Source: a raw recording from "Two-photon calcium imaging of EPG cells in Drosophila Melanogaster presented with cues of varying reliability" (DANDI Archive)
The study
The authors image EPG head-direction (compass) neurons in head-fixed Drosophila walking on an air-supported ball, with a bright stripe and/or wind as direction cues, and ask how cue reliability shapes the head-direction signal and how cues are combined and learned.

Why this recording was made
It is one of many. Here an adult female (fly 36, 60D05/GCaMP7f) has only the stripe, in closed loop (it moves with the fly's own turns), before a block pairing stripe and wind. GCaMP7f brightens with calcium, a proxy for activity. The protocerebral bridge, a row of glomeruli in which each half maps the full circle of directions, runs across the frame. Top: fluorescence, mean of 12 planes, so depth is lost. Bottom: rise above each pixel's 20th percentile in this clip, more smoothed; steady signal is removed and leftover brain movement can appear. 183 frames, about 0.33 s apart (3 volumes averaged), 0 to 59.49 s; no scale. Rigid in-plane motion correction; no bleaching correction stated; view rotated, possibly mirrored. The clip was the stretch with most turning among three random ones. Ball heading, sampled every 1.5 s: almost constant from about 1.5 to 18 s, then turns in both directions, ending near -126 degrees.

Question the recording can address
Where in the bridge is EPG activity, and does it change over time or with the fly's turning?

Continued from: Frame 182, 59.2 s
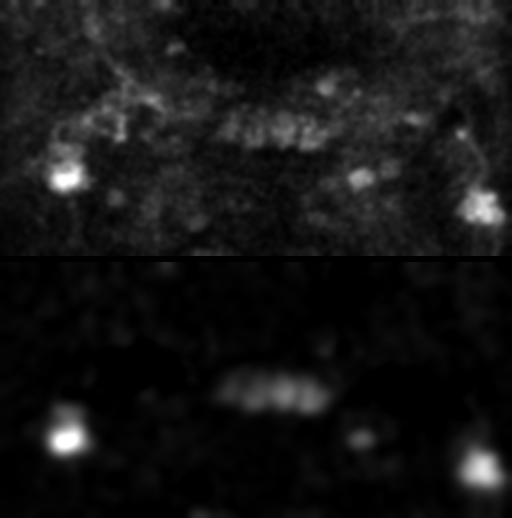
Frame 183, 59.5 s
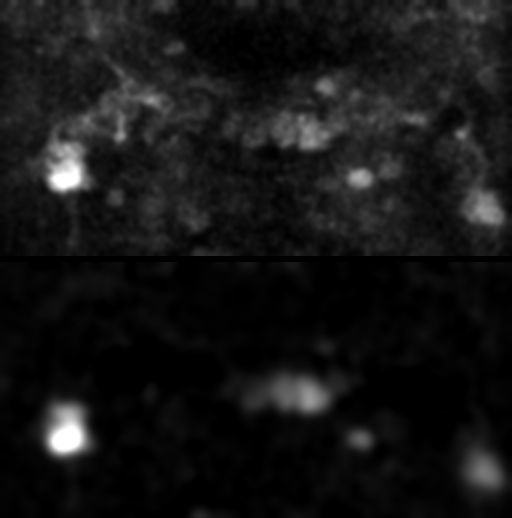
The compass estimate keeps rotating forward and completes most of its wrap-around. In the half that has wrapped, the far lateral glomerulus stays very bright and its inward neighbour strengthens clearly, while the old medial pair fades further. In the other half, the far lateral end dims markedly, the fourth glomerulus in the midline row overtakes the third, and a faint fifth appears beyond it. This confirms that the row was a departing and an arriving patch. The fading remnants fit calcium and GCaMP7f decay after the bump has moved on.

The step is probably about half a glomerulus (20 to 30 degrees) in 0.3 s, so the turn may be easing, although PEN drive still seems one-sided. The nearby soma-like spot stays steady, against brain movement.

Across the clip, EPG activity holds nearly still while sampled heading is constant, and once turning resumes it follows heading swing by swing: every sampled change of 10 degrees or more after 18 s is matched by a bump shift in the same sense. The correlation is about 0.96 with the bump trailing heading by roughly half a second, part of which is GCaMP7f decay and averaging. The bump moves about 1.4 degrees per degree of ball turn, with an uncertain scale because glomeruli are unevenly bright. This is strong support for heading tracking; what happened between heading samples is unknown.

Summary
EPG neurons encode heading as a bump of activity on a ring, which each half of the bridge repeats. From other work, recurrent excitation and inhibition sustain the bump, PEN neurons push it during turns, and ring neurons anchor it to the stripe. Here GCaMP7f shows two patches moving together, about half a glomerulus apart in phase, as the alternating left and right projections of ellipsoid-body wedges predict [PMC9477501]. They rotate by about one glomerulus by 0.7 s, then stay almost fixed until about 18 s, rocking by half a glomerulus or less. Most of their weakening is over by about 3.5 s; they are faintest at 12-13 s, recover partly by 14 s and regain strength from 17 s. A fast rotation follows at 18.3-19.0 s, then repeated swings: forward in the opening direction (about 24, 32.7, 39.9 and 52.6 s) and backward between them (22.2, 31.7, 38.2 and 44.5 s). A slow forward rotation fills 45.4-49.7 s. From 55 s the bump goes farther forward, and at 58.8-59.5 s it wraps: one patch leaves near the midline as activity appears at that half's lateral end, while the other does the reverse. It ends about six glomeruli (270 degrees) forward of its start, two short of a full circle.

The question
The movie clearly answers where activity is and whether it moves. EPG activity occupies two patches, usually of two to three glomeruli, whose position changes throughout; compare 0.0, 19.0, 33.3 and 59.5 s. Matched shifts in both halves, and the wrap-around at 58.8-59.5 s, show one circular estimate represented twice.

It also follows the fly's turning. The bump holds nearly still while ball heading stays within about 2 degrees (1.5-18 s). Afterwards it tracks heading swing by swing: all 21 sampled changes of 10 degrees or more have a bump shift in the matching direction (forward when heading falls), and position correlates with heading at about 0.96, the bump trailing by roughly half a second. Part of that lag is GCaMP7f decay and averaging, so the neural lag is unknown. The bump moves about 1.4 degrees per degree of ball turn, and the opening 50-degree rotation came with only 11 degrees, perhaps catching up with a turn before the clip. Heading sampled every 1.5 s misses fast detail, and stripe-driven and self-motion-driven movement cannot be separated here.

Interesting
1. The bump weakens for seconds without losing its place (to within about half a glomerulus), and is stronger in stretches with more turning. The same relation holds in this fly's stripe-and-wind clip. The network may store heading largely independently of amplitude, with movement drive setting strength, but the partial recovery by 14 s came while heading was constant, so turning is not the only influence. I am moderately confident. Test: regress amplitude on forward and turning speed, with a calcium-insensitive reference fluorophore.

2. The two patches often change brightness in opposite directions as they travel. The same glomeruli are bright or dim in another clip of this fly, so this is largely a fixed property of the glomeruli, such as EPG number, GCaMP7f expression or optical sampling. I am fairly confident of the pattern, not its cause. Test: normalise each glomerulus by its own range over full rotations, and compare flies.

3. The bump seems to move further than the ball turns. This could be a real gain above one, uneven glomerular sampling, or the scaling between ball and stripe. Confidence is low: the ratio varies between about 1.0 and 1.5 through the clip. Test: compare bump position with full-rate ball yaw and stripe position over full rotations, and in darkness. A spot at the edge of the view brightens and dims with bump position more slowly, so it may be a heading-tuned EPG cell body.

